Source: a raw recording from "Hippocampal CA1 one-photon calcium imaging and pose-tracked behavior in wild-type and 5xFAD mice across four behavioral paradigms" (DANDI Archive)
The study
A miniscope collection from dorsal hippocampal CA1 of freely moving wild-type and 5xFAD mice in open-field and contextual fear tasks, some with saline or MK-801. It was made for asking how CA1 cells represent place, movement, objects and context across days, genotypes and treatments.

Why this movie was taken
It is one recording of many, not chosen for its content. Wild-type female H07, 7 months old, is on day 4 of 4 in a 44 x 44 cm arena with four fixed objects. Viral GCaMP6s brightens as calcium rises in active neurons, seen through a GRIN lens. Left: fluorescence. Right: local dF/F above each pixel's 30th percentile in this clip, diffuse background removed, black 0 to white +10%; field-wide changes show only on the left. The clip covers 59.43 s from 82 s into the session; each of 178 frames averages 10 (about 0.34 s). Pixels 2.12 µm. The video was motion-corrected by the authors and is lossily compressed (blocky texture). The animal is not shown. Scored behaviour: mostly in a corner at about 1 cm/s; faster (2 s means of 10 cm/s or more) at 6-8, 20-22, 40-44 and 48-50 s; by the wall 6.8-8.1, 18.6-22.3, 39.5-40.9 and 43.0-48.1 s.

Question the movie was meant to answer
Which spots in the CA1 field change in brightness, when, and does this relate to the mouse's movement or position?

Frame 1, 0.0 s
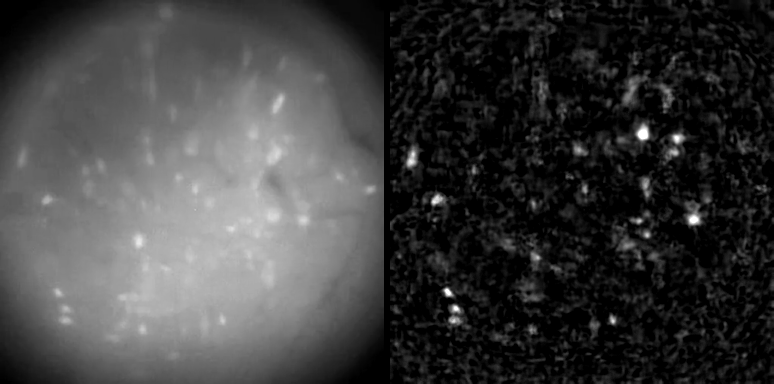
The system is the output layer of the dorsal hippocampus, where CA1 pyramidal cells integrate input from CA3 and entorhinal cortex and fire sparsely, often in bursts. Each burst opens voltage-gated calcium channels, and GCaMP6s reports the calcium entry. Its signal outlasts the spikes by a second or more, so brightness is a smeared record of recent firing. In other work, many of these cells are place cells, active in one part of an arena while the animal runs; during pauses, subsets fire together in sharp-wave ripples. The recording asks which cells become active as this wild-type mouse, on her fourth day here, alternates between lingering in a corner and running.

At this moment only a small subset of CA1 is active. Roughly ten compact, soma-sized sources stand above their own baseline, including two strong ones in the close-up and a trio grouped near the lens edge. Other cells are bright in fluorescence yet nearly silent in dF/F, so their brightness probably reflects strong expression or steady calcium. The diffuse glow is probably neuropil and out-of-focus cells, and the dark streak a vessel. The first scored run is still seconds away, so this activity belongs to a slow period; one frame cannot show whether calcium is rising or decaying.

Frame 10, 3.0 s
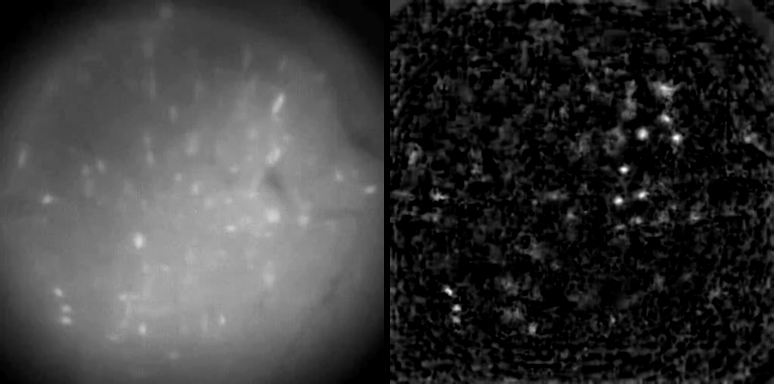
CA1 is handing activity from one small subset of cells to another while the mouse is still outside any scored fast bout. The two strong cells were past their main firing. The one beyond the vessel fades steadily, from about 11% to 4% by 3.0 s, while its partner stays near its maximum until 2.7 s and then drops to about half. Declines over seconds fit GCaMP6s releasing calcium as cells clear it, without much new spiking. The lens-edge trio weakens but persists.

Between 2.0 and 2.7 s, three neighbouring cells near the vessel begin to rise within about half a second of one another and are still climbing at 3.0 s, and another near the strong pair rises slightly earlier. Each probably fired one or more bursts. Their close onset could reflect a ripple-like event at rest or common input tied to her position; without electrical recording, neither is established.

Field-wide fluorescence sinks by about 10% over the same 3 s, as expected if neuropil input is low while she stays slow in the corner.

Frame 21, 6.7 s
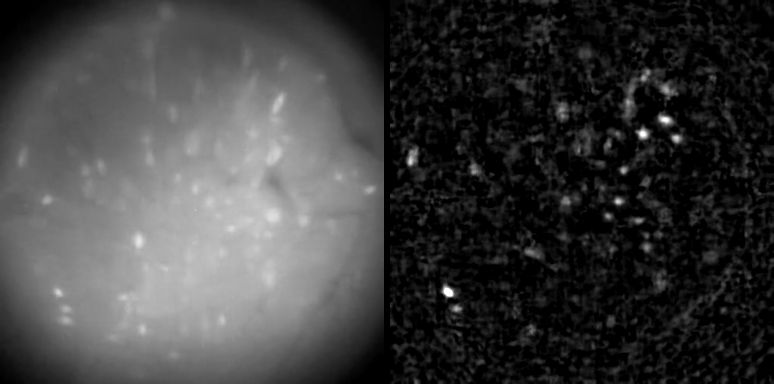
CA1 keeps recruiting a few cells at a time as the mouse goes from slow behaviour into her first fast bout, with no mass switch-on as running begins. A central cell jumps to high dF/F by 3.7 s, together with a broader, probably out-of-focus source nearby, and both fade over about 3 s. This fast rise and slow decay fits a brief burst followed by calcium clearance. Another cell peaks near 4.7 s and fades from then on.

Two neighbours in the close-up climb instead, one of them a strong cell from the start that recovers from about 8% to 13%. They are brightest at 5.4-6.0 s, probably through repeated bursts. One lens-edge cell flares between 4.7 and 5.4 s and stays at the ceiling while its partners remain weak or fade, so the trio is not one unit. Its onset precedes the scored bout; it could reflect position, preparation to move or chance.

Field-wide fluorescence bottoms out near 5.0 s and turns upward from about 5.4 s, slightly before the scored bout, gaining 17% by 6.7 s. Neuropil input rising as she prepares to move or starts moving is the likeliest source.

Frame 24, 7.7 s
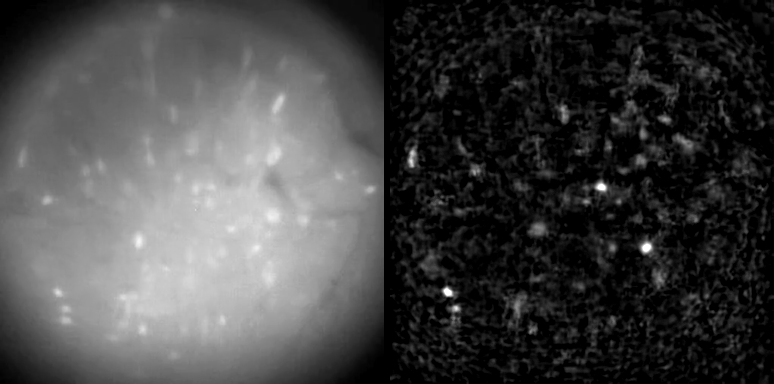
CA1 recruits two more cells strongly during the fast bout, just as the mouse reaches the wall. One lies near the centre of the field, the other among the cells flanking the vessel. Both are barely above baseline at 6.7 s, reach 12-14% by 7.1 s and remain bright through 7.7 s. Such abrupt onsets probably reflect bursts of spikes, with continued firing or slow GCaMP6s decay holding the signal up. A weaker central neighbour joins by 7.7 s. Running through each cell's place field could explain this, as could a response to the wall or to speed; a single pass cannot separate them. A broader source grows more slowly, probably an out-of-focus cell.

Meanwhile the group of three active cells farther along the vessel dims. Each falls smoothly over a second or more, as expected when bursting stops and calcium is cleared. The lens-edge cell stays strongly active, so its signal is not limited to the wall visit.

Field-wide fluorescence climbs a further 9%, consistent with movement-related neuropil input.

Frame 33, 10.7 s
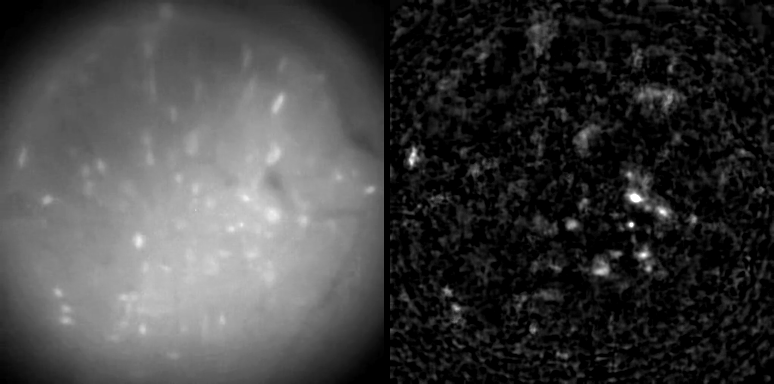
CA1 swaps one active subset for another as the mouse leaves the wall and slows after her fast bout. The central cell recruited at the wall stays strong to about 8.4 s, then falls to a third of its signal by 9.7 s, and its smaller central neighbour peaks around 8.1 s and dims. The vessel-flanking cell dims too, while a neighbour less than 20 µm away comes on weakly and holds. The lens-edge cell drops after 8.1 s. These declines fit calcium clearance once bursting stops.

Cells near the vessel then start at staggered times. One appears by 8.4 s, dips, then strengthens to 10.7 s, probably through repeated bursts. A compact neighbour jumps from baseline at 8.7 s to its peak by 9.4-9.7 s and decays, as after one brief burst, while a third holds steady. Ripples last only about a tenth of a second, so a handover spread over 2 s argues against a single ripple-like event; changing location or several reactivations could drive it.

Field-wide fluorescence keeps rising to a peak at 8.4 s, 0.3 s after she leaves the wall, then falls 15% by 10.7 s. GCaMP6s lag could explain a peak after her speed has dropped.

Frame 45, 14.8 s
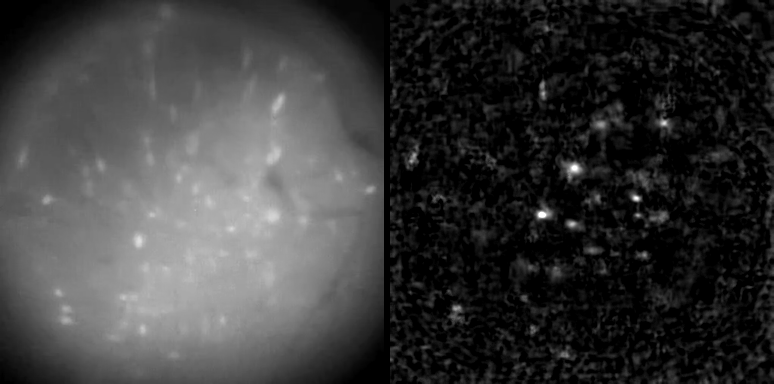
CA1 keeps turning over its active subset although the mouse stays slow and away from the wall, so running is not required to recruit these cells. By 11.4 s, two weakly active cells become strong: one next to the dominant cell near the vessel, the other closer to the centre of the field. All three remain bright through 13.4 s, probably through repeated bursts, although slow GCaMP6s decay and the display ceiling could make firing look more sustained than it was.

The handover follows. A cell beside the central one appears at 13.4 s and is strongest around 13.8-14.4 s as the earlier three weaken; another switches on between 14.1 and 14.8 s, when the vessel-side partner is almost silent. These opposite changes argue against uniform dimming. Staggered recruitment over seconds fits a changing local position, head direction or internal state better than one ripple, though several ripple-like events remain possible. The neighbours follow different courses, consistent with work in freely moving mice in which adjacent CA1 place cells shared no more spatial tuning than distant ones (PMC12933062).

Field-wide fluorescence bumps up by 10% between 12.4 and 13.8 s and sinks again, so it can rise without a fast bout or a wall visit.

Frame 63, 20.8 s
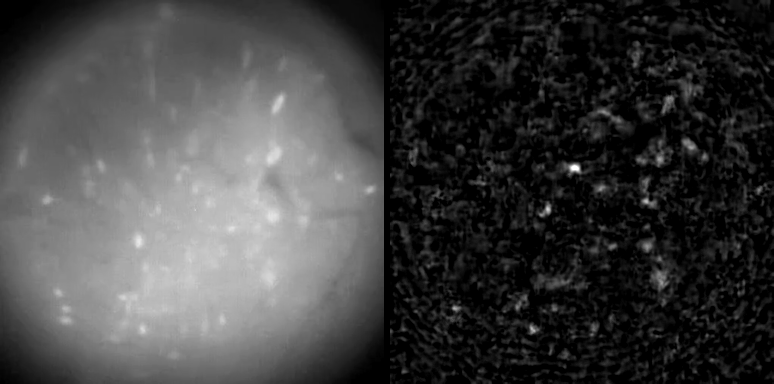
CA1 narrows its activity to a few persistent cells, then loses much of that activity as the mouse reaches the wall and speeds up. The central cell that switched on by 14.8 s stays strong throughout, still at about 12% at 20.8 s. Six seconds near its maximum is long for decay after one burst, so it probably fires repeatedly. Because it spans slow behaviour, wall arrival and the start of running, neither speed nor the wall alone explains it.

The cell that appeared at 13.4 s gains a close neighbour by 15.4-15.8 s. The pair is strongest around 16.5-17.5 s, then fades to a weak remnant, fitting calcium clearance as firing falls. Several vessel-side sources fade earlier. A cell nearer the lens edge rises from about 17 s, before wall arrival, and weakens at 20.8 s.

From about 20 s the two cells that fired together at the first wall visit brighten again, faintly, to about 4%. That is the first hint that a visit to the wall re-engages the same cells.

Field-wide fluorescence is lowest at 16.1 s, rises from about 17.8 s, nearly a second before wall arrival and ahead of the scored fast bout, and is highest at 20.8 s. Approach or arousal may therefore matter as well as running.

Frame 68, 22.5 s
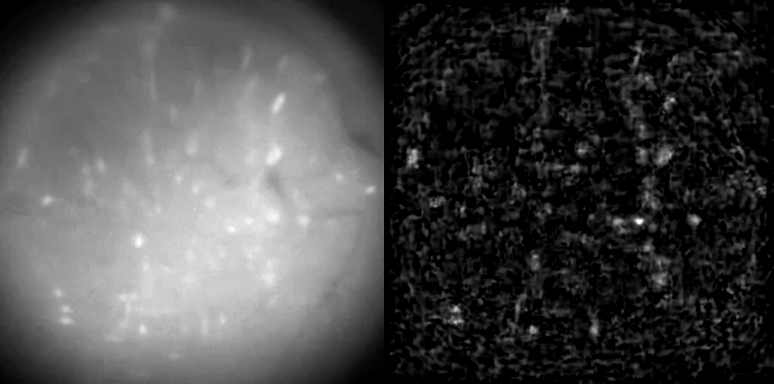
CA1 hands activity between cells during the run along the wall, and it re-engages a cell from the first wall visit. The long-active central cell dims steadily from 20.8 s to about a third of its signal at 22.5 s, consistent with its firing having stopped and calcium being cleared. Meanwhile the vessel-flanking cell that fired on reaching the wall at 7.1 s brightens from about 21.2 s, peaks near 9% at 21.5-21.8 s and halves by 22.5 s, probably after one brief burst. Its central companion from that visit manages only about 4% near 20-21 s. Partial repetition suits place cells met on a similar path, though speed or the wall could also recruit them.

A compact neighbour then switches on at 22.2 s and strengthens by 22.5 s. A weaker source beside it starts slightly earlier, and the cell beyond the vessel becomes clear last. The compact cell that fired just after the first visit stays silent, so this is not the whole earlier sequence.

Field-wide fluorescence keeps climbing to a local peak at 22.5 s, 0.2 s after she leaves the wall and after her fastest running, much as it peaked just after the first wall exit. It therefore does not track speed instant by instant.

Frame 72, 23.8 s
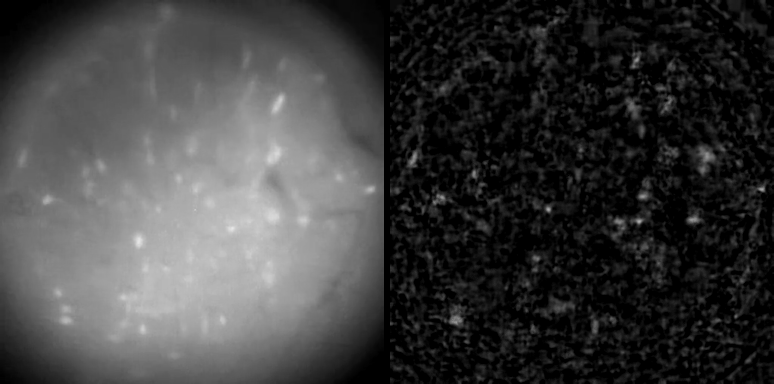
CA1 activity subsides as the mouse moves away from the wall after her fast bout, with only brief further recruitment. One cell near the vessel switches on abruptly at 22.8 s, close to the compact cell that came on at 22.2 s. Both then dim, and by 23.8 s the signals are weak. This fits one short burst in each cell, started about half a second apart, followed by calcium clearance. The cell beyond the vessel fades more slowly. The staggered onsets again suit changing position, though a deceleration response or reactivation on slowing is possible.

A broader source across the vessel emerges at 23.2 s and keeps growing while its neighbours fade, so the decline is not uniform. Its diffuse outline suggests an out-of-focus cell or local neuropil.

Field-wide fluorescence falls 13% by 23.8 s, having peaked just after she left the wall. The fall follows wall departure and slowing, and slow GCaMP6s decay would stretch it over a second or more. The tissue hardly moves sideways, less than half a micrometre, so resettling is an unlikely cause.

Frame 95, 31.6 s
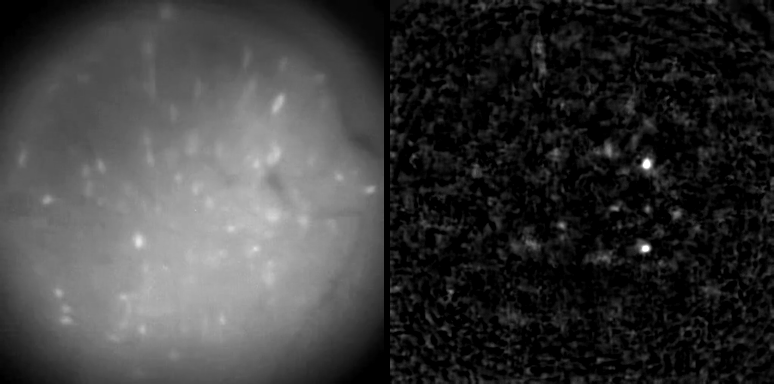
CA1 stays sparsely active while the mouse is slow and away from the wall, until two cells switch on strongly near the end. The broad source across the vessel gains a compact, brighter core by 26.5 s, supporting an active cell over neuropil alone, then fades by 28.9 s. Several weak soma-sized sources take turns, including a short row at 28.9 s, probably small bursts.

The vessel-flanking cell of the earlier wall visits holds about 5% from 28.5 s, jumps from 30.6 s and is near 14% at 31.6 s. A second cell beside the vessel leaves baseline only at 30.9-31.2 s and also reaches the display ceiling by 31.6 s. Each probably fired a strong burst, about half a second apart. In other work, place-cell reactivation at rest accompanies sharp-wave ripples (PMC11984088), but a ripple lasts about a tenth of a second, so one event would not readily explain that lag; separate events, shared input at her present location or chance could. Neither fast running nor wall contact is needed, so the first cell is not a pure wall or speed cell.

Field-wide fluorescence drifts down with fluctuations of several percent, as expected if movement-related neuropil input stays low, yet individual cells still fire strongly.

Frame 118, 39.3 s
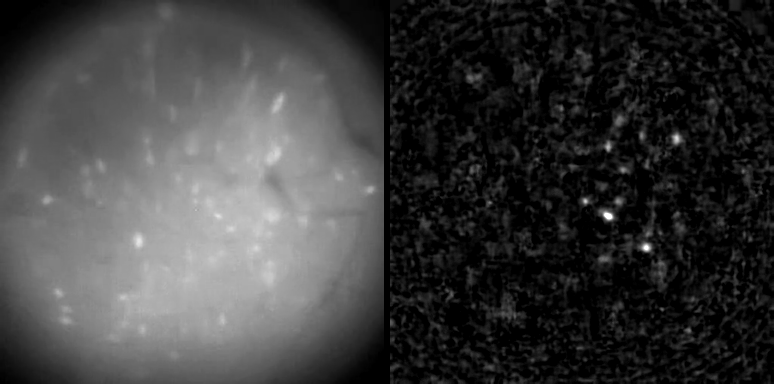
CA1 cells that came on close together now follow separate courses, while new cells join before the next wall visit. The upper vessel-side cell peaks at 32.2 s and dims to about 3% by 37.9 s, as expected when calcium is cleared after firing falls. The vessel-flanking cell instead dips at 32.2 s and surges to a second peak near 17% at 33.2 s, so it burst again. The two did not share one lasting drive.

Recruitment remains staggered: one neighbour peaks near 32.6 s and decays slowly, and another appears at 33.6 s and is mostly gone by 36.9 s. All this happens at about 1 cm/s, so local position, head direction or repeated offline events remain possible.

The vessel-flanking cell then decays smoothly to 3% by 38.3 s and jumps to 9% at 38.6 s, which marks a new burst. A central cell leaps from weak to the display ceiling at 38.3 s. Both start about a second before scored wall arrival, as she begins to move, so approach or position along her path could drive them, as could chance.

Field-wide fluorescence rises by nearly a fifth between 34.6 and 36.9 s while she is slow in the corner, so movement is not its only driver.

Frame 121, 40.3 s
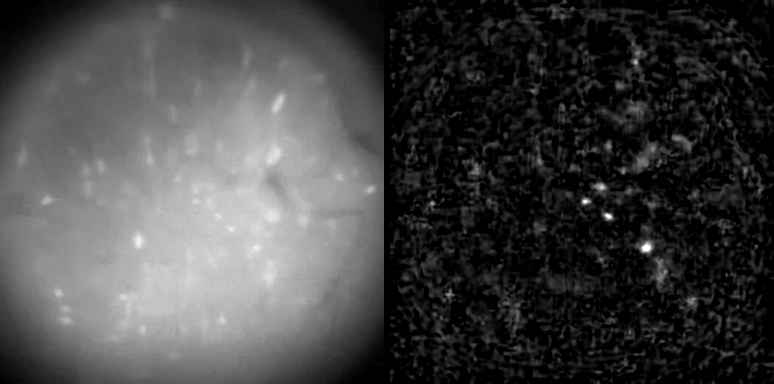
CA1 brings back the cells of the first wall visit as the mouse reaches the wall again and begins her next fast bout. Two neighbours join the active central group: one, faint at 39.3 s, strengthens through 40.0 s; the other comes on at 39.6 s, at wall arrival, and reaches 8% by 40.0 s. Both were recruited in the same setting at 7-8 s. The vessel-flanking cell that fired with them then also climbs to about 16% at 40.0 s, and it was the one that re-fired at the second visit. Repeated joint firing on reaching the wall fits place cells sharing part of her path. A wall or acceleration response remains possible, although these onsets precede or accompany the scored start of running, so high speed alone is an unlikely trigger.

The central cell that reached the ceiling before wall arrival is already dimming by 40.0-40.3 s, consistent with calcium clearance after its burst.

Field-wide fluorescence, rising since 38.6 s, gains another 12% by 40.3 s, repeating its rise around wall arrival and movement and probably reflecting neuropil input.

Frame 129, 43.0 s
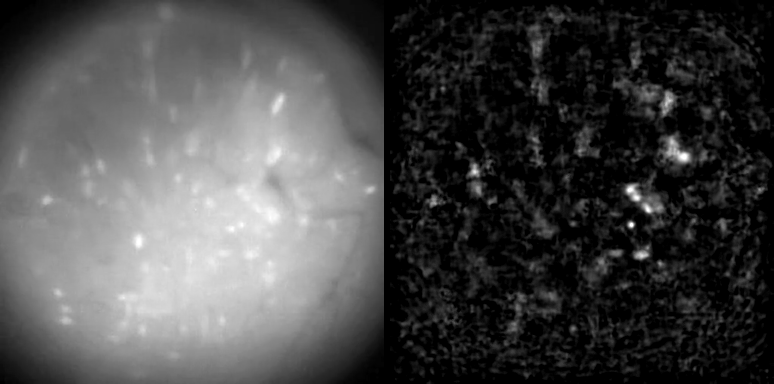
CA1 repeats, in the same order, the sequence it ran after the first wall visit as the mouse leaves the wall and returns to it. The three central cells fade together between 41.0 and 42.0 s, as expected if firing stopped and calcium was cleared. The compact cell that peaked at 9.4-9.7 s then jumps from baseline to 13% by 41.6 s, again about two seconds after the wall cells come on and again as she moves off the wall. The vessel-flanking cell decays while its close neighbour takes over, as before. By 42.6-43.0 s the cell that followed the compact one last time reappears within a cluster beside the vessel.

The whole population pattern matches that of 7-10 s at a fixed delay of 32.6 s, far above time-shuffled traces. Place cells crossed along a similar route explain this best; a stereotyped behaviour with the same timing could too.

New elements join: a short chain beside the vessel and a source across it flare at 42.6-43.0 s, just as she returns to the wall.

Field-wide fluorescence peaks at 41.0 s, within 0.1 s of leaving the wall, dips by 42.3 s and climbs again to 43.0 s.

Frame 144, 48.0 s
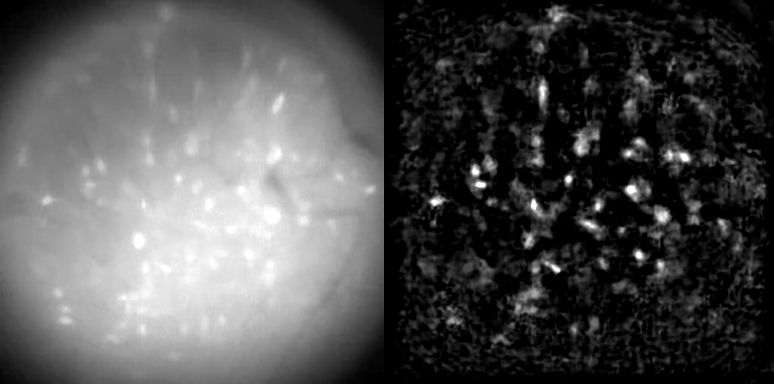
CA1 shifts from a small active group to its broadest recruitment so far while the mouse works along the wall at a moderate 5-7 cm/s between fast bouts. The number of active sources roughly doubles within about 1.5 s of wall arrival and triples by 47 s, too many for one handover.

Their courses differ, which supports separate firing. The cell that dominated after the first wall visit bursts again at 44.3-44.7 s. One central cell is strong from 45.7 to 47.0 s and then fades; its neighbour starts slightly later and peaks at 47.0 s. The cell across the vessel fades after 43.7 s and returns at 46.7-47.0 s, and a vessel-side cell does the same, probably with second bursts. She keeps moving along the boundary, so new place fields met on the way, wall-related input or arousal fit better than ripples, which are typical of pauses.

Steadily bright structures also gain some contrast as the field brightens, but a uniform scaling accounts for only about a tenth of the local change, and the tissue does not move measurably sideways.

Field-wide fluorescence stays high throughout, eases slightly to 46.7 s, and climbs to 48.0 s at the next bout.

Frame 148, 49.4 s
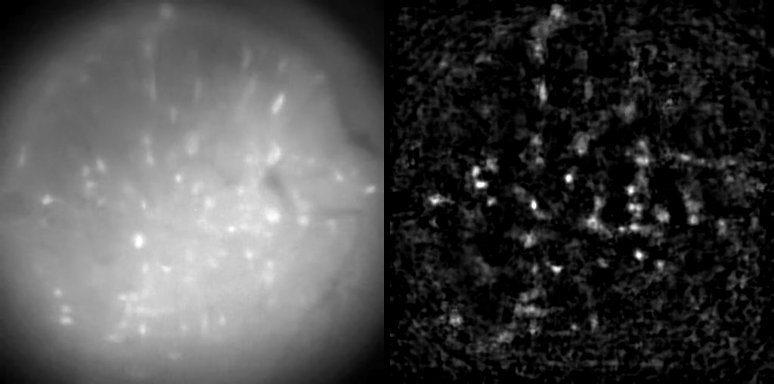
CA1 contracts from its broad recruitment to a smaller active set as the mouse leaves the wall and runs. Across the vessel, a strongly active cell falls from about 13% at 48.0 s to 6% at 49.4 s, and a cell nearer the field's centre shrinks to a compact remnant, as expected if firing falls and calcium is cleared. Several broader, probably out-of-focus sources weaken with them, most clearly after 48.7 s. A compact central cell and a pair farther across the field stay bright, so the decline is not uniform; continued bursts or slow GCaMP6s decay could sustain them.

A short chain of small spots beside the vessel emerges by 48.7 s and strengthens by 49.0 s. New bursts at her changing position could explain it, but its straight rows may partly be compression texture, so it is weak evidence for new firing.

Field-wide fluorescence first rises to its highest value of the clip so far at 48.4 s, 0.3 s after she leaves the wall, then falls 14% by 49.4 s, within the fast bout. As at each earlier visit, the peak comes at wall exit, so wall departure or a lagged neuropil response fits better than speed alone.

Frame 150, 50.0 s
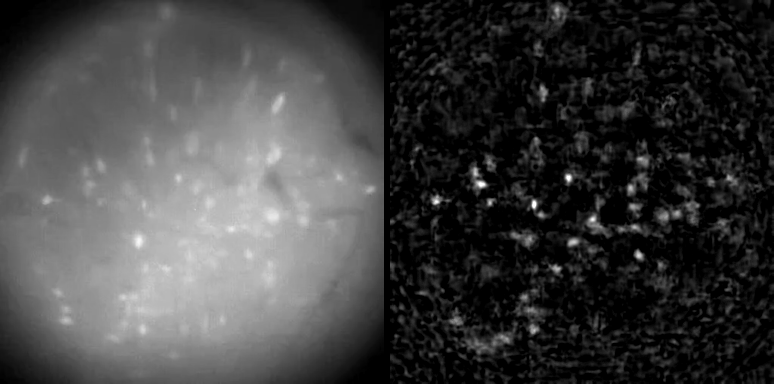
CA1 keeps quieting as the fast bout ends away from the wall, but it still recruits at least one cell. A central cell that is near baseline at 49.4 s becomes faintly active by 49.7 s and clear by 50.0 s, against the general decline. It probably fired a burst, perhaps at a new place along her path, though slowing could also drive it.

Two compact central cells and the pair farther across hold their signal, consistent with continued firing or slow GCaMP6s decay. The vessel-side chain dims together with the nearby streak, so it follows the general loss of brightness and remains doubtful as separate firing.

Field-wide fluorescence falls by a further tenth, as expected if neuropil input is waning, but its fall began during running, just after she left the wall, so slowing alone cannot explain it.

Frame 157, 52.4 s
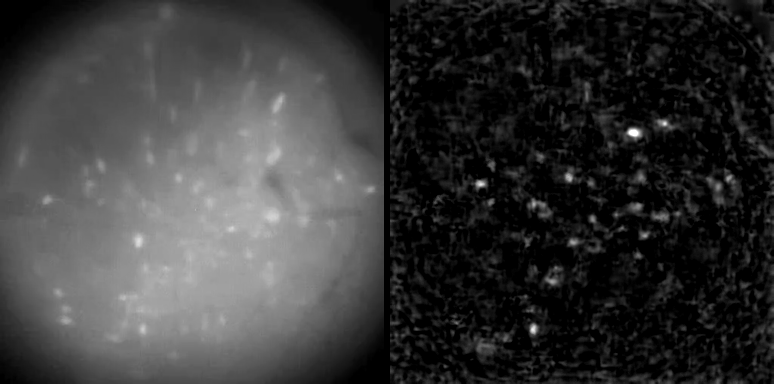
CA1 continues to quiet after the run, but two neighbouring cells near the vessel fire against the decline while the mouse is slow and away from the wall. The first is weakly active from 50.4 s and strengthens from 51.7 s to about 8% at 52.0 s, probably a small burst followed by a larger one. It lies where a cell of the strong early group climbed at 5-6 s, so that cell probably returns as she again lingers in a corner. The second is silent at 51.0 s, emerges by 51.7 s and reaches 16% at 52.0 s, then starts to decay. It had shown nothing in that early period, although it sits close to the other strong early cell. A ripple-like event could link their rises around 51.7-52.0 s, but the first cell's head start leaves local position or separate inputs equally possible.

The two compact central cells and the pair farther across dim, as expected from calcium clearance. The cell toward the lens edge that rose at 17-19 s strengthens again by 51.7 s and persists, while a diffuse patch beside it largely disappears, probably out-of-focus activity or neuropil. Field-wide fluorescence falls further, by about an eighth, consistent with less movement-related input.

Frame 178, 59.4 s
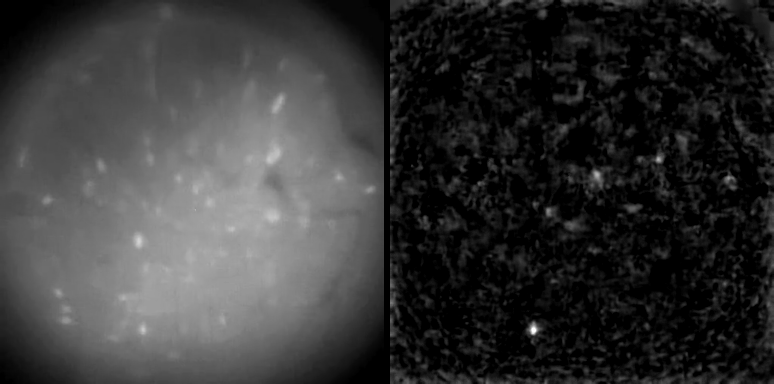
CA1 settles into a sparse state like that of 24-31 s while the mouse is slow and away from the wall, but a few cells keep firing. The two vessel-side cells fade to near baseline by 55.7 s, fitting calcium clearance after their bursts. Two more cells near them are clear by 53.7 s. One is almost gone at 54.7 s, while the other holds 7-8% to about 57.8 s and is still visible at the end, longer than one burst would readily explain. A neighbour nearer the centre dims at 54.7 s, peaks at 55.7 s and then fades, probably after a second burst.

The cell toward the lens edge weakens slightly around 54.7-55.7 s, then strengthens and holds, so it probably resumed bursting. A diffuse central patch at 58.4 s gains a brighter core by 59.4 s, perhaps an out-of-focus cell becoming active.

Field-wide fluorescence ends near its lowest, despite a brief rise at 57.8 s, consistent with reduced neuropil input. Across the clip it rose around wall visits and peaked as she left the wall. Individual cells mostly changed on their own schedules, but one set fired in the same order on two wall trips. That is how place cells should behave, although too few visits and no coordinates were available to map fields.

